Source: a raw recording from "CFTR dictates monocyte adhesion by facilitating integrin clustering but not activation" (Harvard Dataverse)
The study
The authors examine how the chloride channel CFTR, mutated in cystic fibrosis, affects monocyte adhesion and integrins. The collection holds flow-chamber recordings from three days, with or without the chemokine CCL2 and with 0, 10 or 50 uM CFTR inhibitor, so that cell behaviour under flow can be compared.

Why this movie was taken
It is one field of the condition with CCL2 and no inhibitor. 'Adherence' names the assay and does not describe each cell. The monocytes' source is not recorded (other folders use human blood monocytes). The paper describes a chamber coated with P-selectin and ICAM-1. Single panel, transmitted light with DIC-like relief; nothing is fluorescent and integrins are not labelled. Dark bands at top and bottom appear to be channel walls. Flow runs right to left (inferred). Shear stress and time since perfusion began are unknown; no addition during the movie is recorded. 30 raw frames, 0.1 s apart (inferred), 0 to 2.9 s; 512 x 512 px, about 0.97 um per pixel (inferred). Fixed contrast, no registration. Cell density differs between fields, and so short a movie cannot show slow changes.

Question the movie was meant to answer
How do individual monocytes in this field behave under flow over about 3 s, and do they all behave alike?

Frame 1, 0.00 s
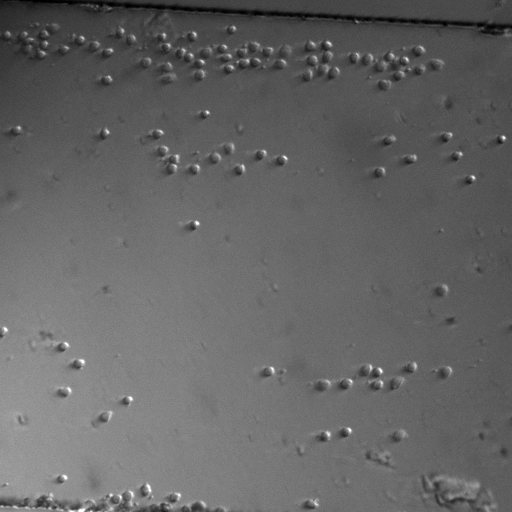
These are probably monocytes in a flow chamber that mimics an inflamed vessel wall, coated, as the paper describes, with P-selectin and ICAM-1. In known leukocyte biology, PSGL-1 on the cell's microvilli forms fast, short-lived bonds with P-selectin, so a cell pulled along by flow tethers and rolls. CCL2 acting through CCR2 then switches on integrins such as LFA-1 (αLβ2), and their firmer grip on ICAM-1 can stop the cell. The study asks whether CFTR affects this step; with CCL2 and no inhibitor, this field should have both the chemokine signal and working channels, if the cells express CFTR.

Many cells already lie at or near the coated surface, most densely along one side wall, where drag is usually lower, with short rows elsewhere along the flow axis. Such rows could arise when bound cells help capture others downstream, or simply from uneven coating or delivery. Most cells are compact and round, roughly 10–12 µm across, with steep relief, so they have spread little; a few look broader and lower in relief, perhaps flattening or slightly out of focus. One still frame cannot separate arrested cells from slow rollers, and integrin state is not visible. Displacement over the next 3 s will test which cells are held.

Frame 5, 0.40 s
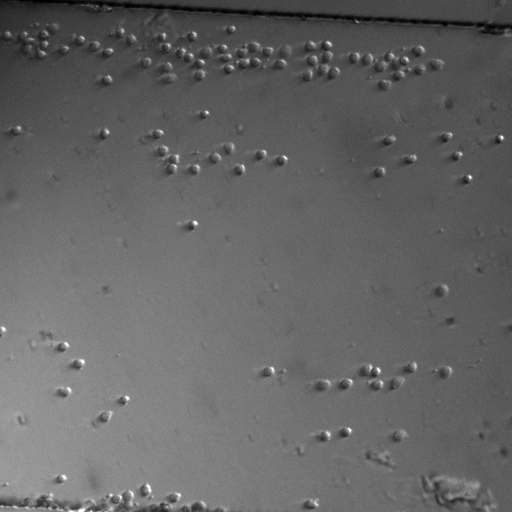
Under the same flow the cells are behaving differently: most hold their place while a few creep downstream, as expected if the moving ones are rolling on short-lived bonds. One small, round cell among the scattered ones downstream and a compact cell near the upstream end each advance about 3 µm in 0.4 s, roughly 8 µm/s. A smaller round cell farther upstream, the isolated mid-channel cell and the small cell of a touching pair move a little under 2 µm, and a small cell near the opposite wall just under 1 µm. A cell carried freely beside the surface would probably go much faster, so adhesive bonds are likely slowing these cells. The scattered downstream cell covers about 2.5 µm in the first 0.2 s and then slows to a few µm/s, perhaps because a new tether took load.

The crowd along the side wall and most cells in the rows shift by no more than about 0.1 µm. Integrin–ICAM-1 bonds could hold them, but 0.4 s cannot exclude a pause on P-selectin. The movers are mostly compact, and the broader, flatter cells stay put, consistent with larger contacts resisting drag better.

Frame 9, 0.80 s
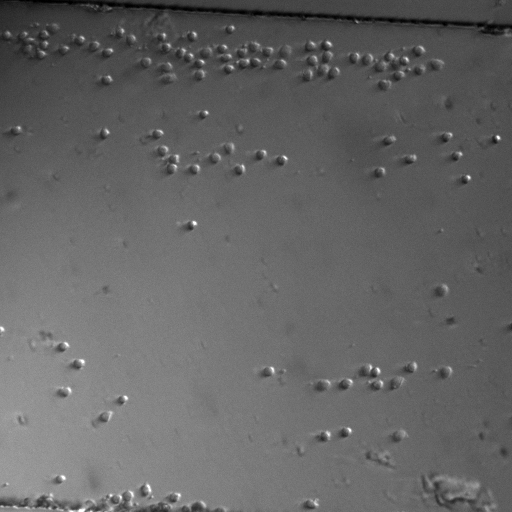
The field still splits into held cells and slow rollers, but the rollers no longer keep pace with one another. The small round cell at the upstream end doubles its pace, advancing about 3.4 µm, roughly 8–9 µm/s, at a fairly even rate. The scattered downstream cell falls to about 1.6 µm, and the small cell of the touching pair, now pressed against its larger neighbour, nearly stalls. Uneven speed is what rolling on few bonds would produce: a cell slows while loaded P-selectin–PSGL-1 tethers hold and quickens when fewer of them share the drag. For the pair, the neighbour may simply be in the way.

The compact cell a little downstream of the upstream roller also slows, to about 1.4 µm, while its immediate neighbours stay put. Because these cells probably experience similar flow, they likely differ in bond number, contact area or integrin engagement rather than drag alone. The side-wall crowd and most cells in the rows have now held for 0.8 s, making a brief pause less likely, though firm integrin arrest is still unproven.

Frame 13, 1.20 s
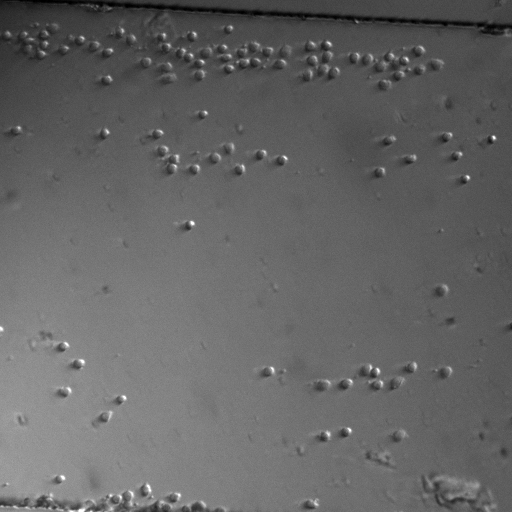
Rolling continues unevenly: the small round cell at the upstream end reaches its fastest stretch so far, about 4.2 µm in 0.4 s, roughly 10 µm/s. It accelerates to about 14 µm/s between 0.9 and 1.1 s and then eases back. Partial loss of its tethers followed by capture on new P-selectin bonds could produce this sequence; in neutrophils rolling on P-selectin, each tether break causes a forward microjump (PMC4928115). The bonds are not visible here.

The isolated mid-channel cell and the scattered downstream roller each gain only about 2 µm, while the compact cell just downstream of the fastest roller creeps less than 1 µm. The small cell near the opposite wall slows to about 0.4 µm. CCL2 exposure has therefore not brought every cell to a stop, perhaps because integrin engagement, ligand density or contact time differs between cells.

One compact cell close to the side wall creeps about 1.5 µm, so that crowd is not uniformly held. Most of its members and the row cells have now resisted flow for 1.2 s, consistent with integrin–ICAM-1 arrest, although multiple selectin bonds remain possible.

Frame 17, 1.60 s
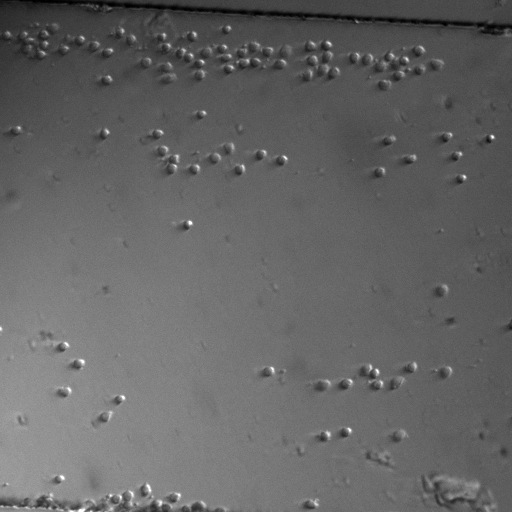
The two upstream rollers trade pace, which suggests that each is governed by its own bonds rather than by a change in flow. The small round cell at the upstream end drops to about 1.6 µm in 0.4 s, 4 µm/s, and only about 0.2 µm per 0.1 s from 1.4 s. Its compact neighbour, which had been creeping, lurches about 2.7 µm between 1.4 and 1.6 s, near 14 µm/s. A slow phase in one cell and a release in the other fit intermittent P-selectin tether loading and breaking, with too little integrin grip so far to hold either.

Slower rollers persist too. The isolated mid-channel cell, the solitary cell between the side-wall crowd and the nearby row, and the compact cell nearest the side wall each gain about 2 µm, the scattered downstream cell about 1 µm. Neighbours in the crowd hold. In the touching pair the small cell shifts about 1 µm as it edges around its neighbour's flank.

The movers are mostly compact with steep relief, probably with small contacts, while the broad, flatter cells remain fixed. Contact area could therefore separate the groups, but many compact cells also hold, so bond number or integrin state probably matters as well.

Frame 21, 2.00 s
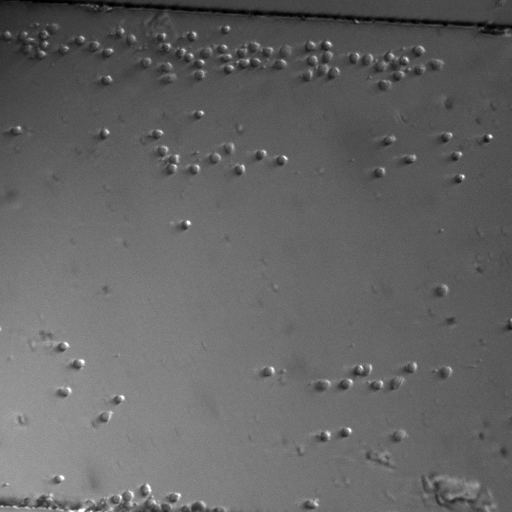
A small cell slips past a neighbour that stays put, showing how unequal adhesion can be within a single touching pair. The small round cell, pressed until now against the upstream side of the larger one, jumps roughly 10 µm between 1.7 and 1.8 s, overlapping the larger cell, then slows to 2–3 µm per 0.1 s on its downstream side. The jump, near 100 µm/s, suggests that the bonds holding it broke and flow carried it over or tightly around its neighbour. Renewed P-selectin tethering probably slowed it again. Leukocytes can also bind each other through L-selectin and PSGL-1, so cell–cell tethers may have contributed.

The larger cell does not shift despite this contact, consistent with integrin–ICAM-1 arrest or many selectin bonds. Movers are therefore not only isolated cells. Against the opposite wall another round cell works past its packed neighbours, gaining about 6 µm and reaching nearly 20 µm/s.

Elsewhere, the upstream roller stays slow at about 5 µm/s, its compact neighbour slows to about 3 µm/s, the mid-channel cell keeps creeping, and most side-wall cells hold.

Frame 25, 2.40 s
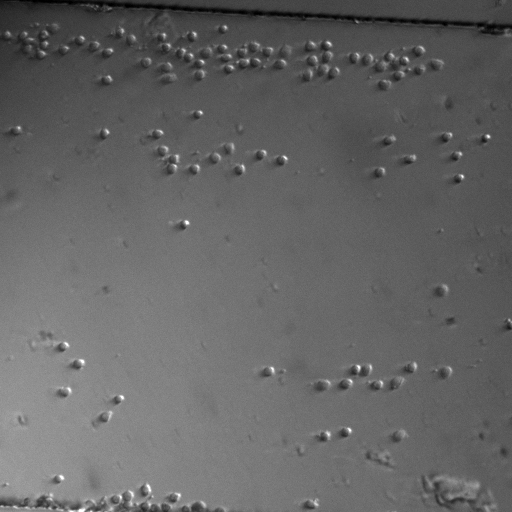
The small cell that jumped past its neighbour has been recaptured as a slow roller rather than arrested. It advances about 3 µm in 0.4 s, roughly 7 µm/s, far below its jump speed, while still touching the larger cell's downstream side. Fresh P-selectin–PSGL-1 bonds to the surface could carry the load, or a lingering cell–cell tether could share it. The larger cell has not been dragged along at all, so its hold on the surface is much the stronger.

Rolling speeds continue to diverge. The upstream roller keeps to about 5 µm/s, while the compact cell nearest the side wall goes nearly 3 µm in 0.4 s, most of it in a burst between 2.2 and 2.4 s. The isolated mid-channel cell gains about 1.5 µm. The scattered downstream cell slows to about 1 µm/s, and the small cell near the opposite wall, which rolled at 2–3 µm/s in the first 0.8 s, now gains only about 0.3 µm. Both decelerate as cells gaining bonds would. Most other side-wall and row cells have now held for 2.4 s, strengthening the case for stable adhesion without identifying its receptor.

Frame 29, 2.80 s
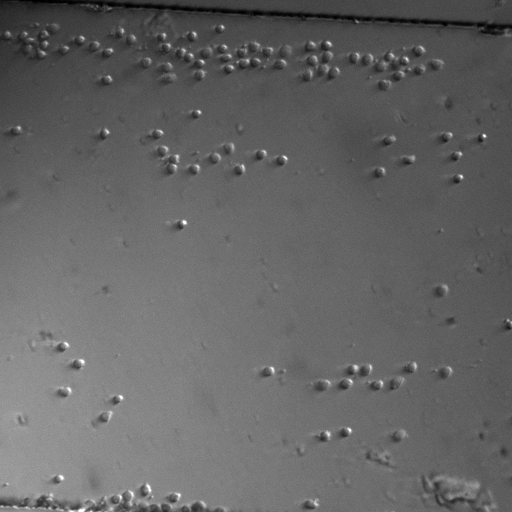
The small cell of the touching pair keeps rolling and only now separates from its larger neighbour. It advances about 3 µm in 0.4 s, more than half of that in one step after 2.7 s, while the larger cell stays put. A lingering cell–cell tether that broke could explain the sudden step, but rolling on P-selectin explains it equally well.

The upstream roller speeds up again to nearly 4 µm, about 9 µm/s, and the compact cell nearest the side wall gains about 3 µm. The isolated mid-channel cell gains about 2.4 µm, and the solitary and scattered downstream cells about 1 µm or slightly more.

Two cells change state in opposite directions. The small cell near the opposite wall, after slowing since early in the movie, moves no more than about 0.2 µm; this is the closest any roller comes to arrest, as growing integrin engagement would produce, though a selectin-held pause looks the same. In the upstream scattered group, an elongated cell that had barely crept gives way by about 0.6 µm after 2.4 s and then edges on, so its hold was partly released. Most side-wall and row cells hold throughout, so stable adhesion and slow rolling coexist under the same CCL2 condition.

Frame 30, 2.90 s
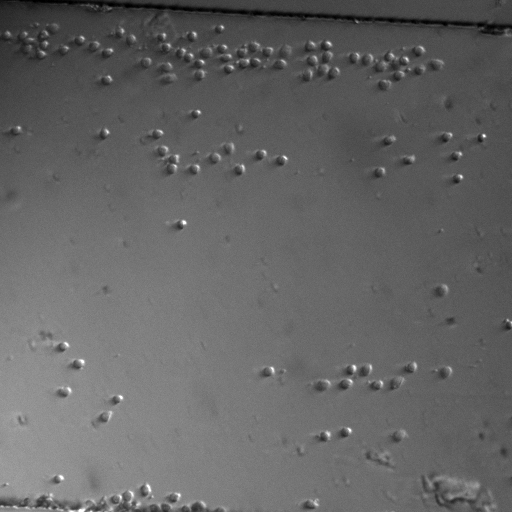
The small cell of the former touching pair is still rolling as the movie ends, so its larger neighbour has not kept hold of it. It advances about 1.3 µm in 0.1 s and the gap behind it widens slightly, while the larger cell stays put. A second abrupt slip occurs against the opposite wall: the round cell that had worked past its packed neighbours leaves its place, and a similar rounded body now lies about 10 µm farther downstream. It is probably the same cell, its restraining bonds or its neighbours' grip having given way. The upstream roller shifts by only about 0.3 µm. So short an interval cannot show whether any roller has arrested.

Over 2.9 s the cells do not behave alike. Most stay bound, a minority roll at one to about 10 µm/s, and one or two briefly slip much faster. That range fits selectin tethering in the movers and integrin–ICAM-1 adhesion or many selectin bonds in the held cells, but the receptors are not visible. CCL2 without inhibitor is therefore compatible with both states here. This field alone cannot show what CFTR contributes, nor whether the rollers would stop later.

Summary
In this P-selectin/ICAM-1 chamber, flow drags on the monocytes and adhesive bonds resist. In known leukocyte biology, brief P-selectin–PSGL-1 bonds allow rolling, and CCL2-activated integrins can then arrest the cell. From 0 to 2.9 s most cells held position to within about 0.1 µm, while roughly a tenth crept downstream. The fastest sustained roller, near the upstream end, went about 19 µm, averaging 6–7 µm/s, but varied from 4 to 10 µm/s with a peak near 14 µm/s at 0.9–1.1 s. Its compact neighbour covered about 12 µm, mostly before 1.6 s, including a lurch at 1.4–1.6 s. The mid-channel cell and the one nearest the side wall also moved about 12 µm. Between 1.7 and 1.8 s a small cell jumped about 10 µm past a stationary partner, then rolled on at several µm/s, probably recaptured by new bonds. A cell against the opposite wall edged past its neighbours and probably slipped about 10 µm after 2.7 s. One small cell near that wall slowed from 2–3 µm/s almost to a stop, while a cell in the upstream scattered group, nearly fixed until 2.4 s, had shifted nearly 2 µm by 2.9 s, so holding may be reversible.

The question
The cells do not behave alike. Most stay bound for the whole movie, including most of the side-wall crowd. A minority roll at average speeds of about 1–7 µm/s, and one cell slips near 100 µm/s for about 0.1 s before rolling again. The movie answers the behavioural question clearly for these 3 s: the 0.00, 0.80, 1.60, 2.40 and 2.90 s frames separate held from rolling cells, and 1.7–1.8 s shows the slip. It answers the mechanism only partly, because integrin state is invisible. Companion fields from the same day help: away from the walls, 90% and 97% of tracked cells rolled more than 1 µm in 2.9 s in two fields without CCL2, against 9–15% in this and two other CCL2 fields. Holding here is therefore probably CCL2-triggered, most likely integrin arrest, rather than selectin bonds alone. One field cannot show CFTR's contribution; elsewhere, CFTR-deficient monocytes are reported to activate integrins but cluster them poorly, and so adhere less (PMC13685610).

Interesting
Rollers change speed in opposite directions. After 1.6 s the upstream roller's compact neighbour and the scattered downstream cell slow from about 5 to 2 µm/s, and the small cell near the opposite wall nearly stops, while the solitary and near-wall cells speed up and the mid-channel cell keeps its pace. The slowing cells may be gaining integrin bonds, or meeting denser coating. The speeds are certain, their cause is not. Track cells for minutes with LFA-1 blockade and map ligand density.

The residual rollers are no slower than cells without CCL2: median about 3 µm/s here against about 2 µm/s there. They may have escaped the chemokine signal altogether rather than being partly arrested. This is speculative, from few cells. Stain for CCR2 and active integrin after tracking.

A small cell passes a larger one that holds. Contact may have held it back before release, by a cell–cell tether or by simple obstruction. The passing is certain, the tether speculative. Test with L-selectin or PSGL-1 blockade and faster imaging.

Movers are mostly compact, with steeper relief than most held cells, while broad, flat cells hold. Contact area may stabilise adhesion, or movers may be another leukocyte type. The association is moderate, since many compact cells also hold. Combine CD14 labelling with interference reflection imaging of contacts.

